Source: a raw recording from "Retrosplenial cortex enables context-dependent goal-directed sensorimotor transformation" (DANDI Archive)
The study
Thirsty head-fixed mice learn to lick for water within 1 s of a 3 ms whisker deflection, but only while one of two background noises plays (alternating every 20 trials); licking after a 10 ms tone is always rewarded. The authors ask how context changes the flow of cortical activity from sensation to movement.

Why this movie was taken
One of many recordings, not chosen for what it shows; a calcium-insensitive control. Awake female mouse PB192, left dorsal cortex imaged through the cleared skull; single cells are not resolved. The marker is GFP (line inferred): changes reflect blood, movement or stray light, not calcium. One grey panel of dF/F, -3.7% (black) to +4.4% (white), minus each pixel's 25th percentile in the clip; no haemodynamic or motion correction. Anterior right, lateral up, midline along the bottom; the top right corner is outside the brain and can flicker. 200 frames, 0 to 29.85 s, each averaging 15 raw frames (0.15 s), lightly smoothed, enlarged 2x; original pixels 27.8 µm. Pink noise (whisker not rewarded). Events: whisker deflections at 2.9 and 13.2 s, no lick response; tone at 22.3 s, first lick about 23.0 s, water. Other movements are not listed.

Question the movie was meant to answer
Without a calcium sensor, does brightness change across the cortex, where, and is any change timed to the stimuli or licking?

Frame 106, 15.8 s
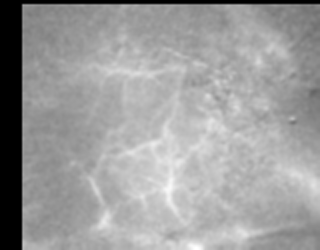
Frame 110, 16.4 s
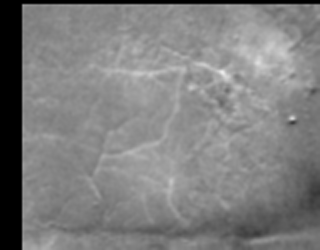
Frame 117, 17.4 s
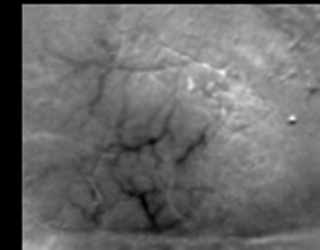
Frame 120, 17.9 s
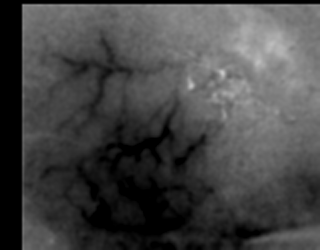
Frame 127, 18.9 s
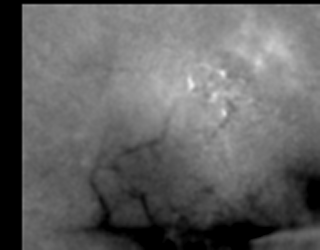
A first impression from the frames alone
Two large arterial dilations fill nearly complementary territories, possibly a blood map of which body part moved. Seen: at 17.9 s the medial and posterolateral trees and their tissue reach the display floor while anterolateral tongue/jaw cortex stays comparatively bright. At 23.7-24.6 s the tongue/jaw loop and its enclosed tissue are dark while medial cortex, the midline and medial frontal cortex stay bright. The two share some trunks, but the cores hardly overlap. Both follow an abrupt brightening and a displacement. Established: arteriolar dilation is partly local and roughly follows somatotopy. Inference: the unlisted event near 15.5 s may have been a limb or trunk movement, since medial central cortex is near limb areas, whereas the second was licking. Calcium-independent signal could then carry behaviour-specific maps, which a global regressor would not remove.

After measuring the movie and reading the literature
Two probable blood surges darken different cortical areas
In a mouse whose brain glow cannot report neural activity, two probable surges of blood darkened different parts of the cortex; licking was followed by a similar brightness pattern in three mice, but nothing recorded shows that the place of darkening tells which body part moved.

The test that the movement-map idea needs, scored limb, trunk and jaw movement, cannot be run: there is no video here. The part that could be tested, whether licking darkens jaw cortex more than limb cortex, came out against it.

What is seen is real. The mouse expresses GFP, which does not report calcium, yet twice in thirty seconds large areas darken along branching vessels, as expected if vessels widen and blood absorbs more light (established physics; that these are arterioles is inferred). The event near 18 s is medial with a posterolateral tree and has no listed cause. The event near 24 s, after licking began, centres on the loop around tongue/jaw cortex.

'Nearly complementary' is too strong. The maps are uncorrelated (r -0.09), and their darkest parts overlap slightly above chance, 22% against 15%, or 28-30% with other baselines. A speck shows opposite displacements in the two events and a shadow covers one corner in the second, so the midline, frontal and posterolateral contrasts are contaminated. The dark trees outlast the displacement, so motion is not the whole story.

Licking does leave a reproducible pattern. In 8 of 8 first licks, from three mice, the map about one second later correlates at 0.48 or more with a template from the other animals. Shifting the lick times gives p = 0.0004, and 0.0012 without this movie. The second event fits the template (0.60), the first does not (-0.38). But the pattern is broad. Tongue/jaw cortex is not unusually dark relative to limb cortex after any of 8 licks; it brightens after two. A whisker trial without licking matches at 0.57, and tongue/jaw-biased darkening occurs with no listed lick. Licking also moves the brain, which may contribute.

The medial pattern is common. A milder one at 12.5 s matches the first event at r 0.85. It resembles late maps after 4 of 8 licks, but for the seven licks in other clips this is no more than at random times, so a spread from jaw to medial cortex is not shown either. Limb movement and general arousal remain open for the first event.

The technical warning stands in part: global regression removes 49-79% of variance across GFP clips and here leaves about 1.5% of opposite sign in tongue/jaw cortex.

The source passages read describe control image series after whisker trials, not these maps. Region- and behaviour-dependent GFP signals are published (PMC12119086), as are patterned control signals in a licking task (PMC8285666). What remains new is modest: a lick-aligned GFP pattern shared by three mice, cause untested.

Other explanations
1. Generic arousal or vasomotor episodes of varying location, not movement-specific. For: both territories darken without listed events; no jaw-over-limb selectivity after licks; cores spread. Against: the lick-aligned pattern is reproducible across animals. About 30% as the whole account.
2. A was limb or trunk movement, B jaw movement (the reader's reading). For: A is centred near limb cortex; opposite speck polarity suggests different displacements; A fails the lick template. Against: no movement record, and the five points listed above. About 20%.
3. Lateral-to-medial spread after licking. For: in the main movie the dark patch is medial by 26-27 s; late maps resemble A (r above 0.5) after 4 of 8 licks. Against: for the 7 other licks this is no more than at random times (percentiles 29-83, or 34-85 without the strip). About 10%.
4. Brain displacement, tilt, stray light or occlusion. For: speck displacement, corner shadow, midline brightness; licking moves the brain, so the early lick window may contain motion. Against: dark trees outlast speck displacement; lick result survives removal of midline strip. About 10% as main cause of the two territories; not excluded as a contributor to the shared lick pattern.
5. Baseline or clipping. Maps differ with three baselines; only 6-9% clipped. About 3%.
These overlap and do not sum to one.

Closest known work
Nearest: PMC12119086 (opened; eLife 2025). GFP signals in widefield and two-photon imaging change with locomotion and visual stimuli, are spatially heterogeneous over cortical regions and have a complex relation to behaviour; it names chewing and licking as strong drivers of brain movement. Same: calcium-independent, behaviour- and region-dependent GFP change. Differs: V1 and ACC averages; no lick-aligned dorsal cortex map in the parts read. Left as new: a lick-aligned GFP pattern shared by 3 animals, and two different single-event vascular maps in one clip.
PMC8285666 (opened by keyword; Neuron 2021): tdTomato controls in a licking task show negative signals in visual cortex and positive ones in midline/frontal regions. Same: patterned calcium-independent signals, including midline/frontal brightening. Differs: trial averages, no movement types. It makes the lick-aligned pattern less new.
PMC8802326 (opened by keyword): facial and body movements drive spontaneous haemodynamics; movement-driven dilation correlates with neural activity. Methods guide, no such map.
PMC11209646 (abstract only): arousal influences distinct cortical regions for voltage and haemodynamics; supports the arousal rival.
PMC7332290 (opened by keyword): cortical GCaMP correlated with tongue, whisker and hindlimb movement; calcium, not blood.
PMC6800083 and PMC4198541 were not in the open collection, so earlier work on locomotion blood-volume maps was not checked.

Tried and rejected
Strict complementarity: rejected (r about 0, overlap above chance). Focal tongue/jaw selectivity after licks: not supported (0 of 8). My first test had suggested tongue/jaw bias (mean z -1.14, shuffled p 5e-5), but it ignored autocorrelation and did not compare with limb cortex. Lick-linked medial spread: not above random times. Display clipping or baseline as cause: rejected. Displacement as sole cause: rejected for the two main events. Event A as unique in the clip: rejected; the 12.5 s darkening matches at r 0.85. A first speck measure used a misplaced window, replaced in a check. A check was empty. GCaMP movies as negative control: set aside.
Could processing produce it? Subtracting a fixed percentile cancels in difference maps; 15-frame averaging and smoothing blur motion but cannot draw branching trees. Clipping flattens the deepest parts. The clips are short excerpts chosen around trials (8 licks, 3 mice), so frequencies cannot be estimated.

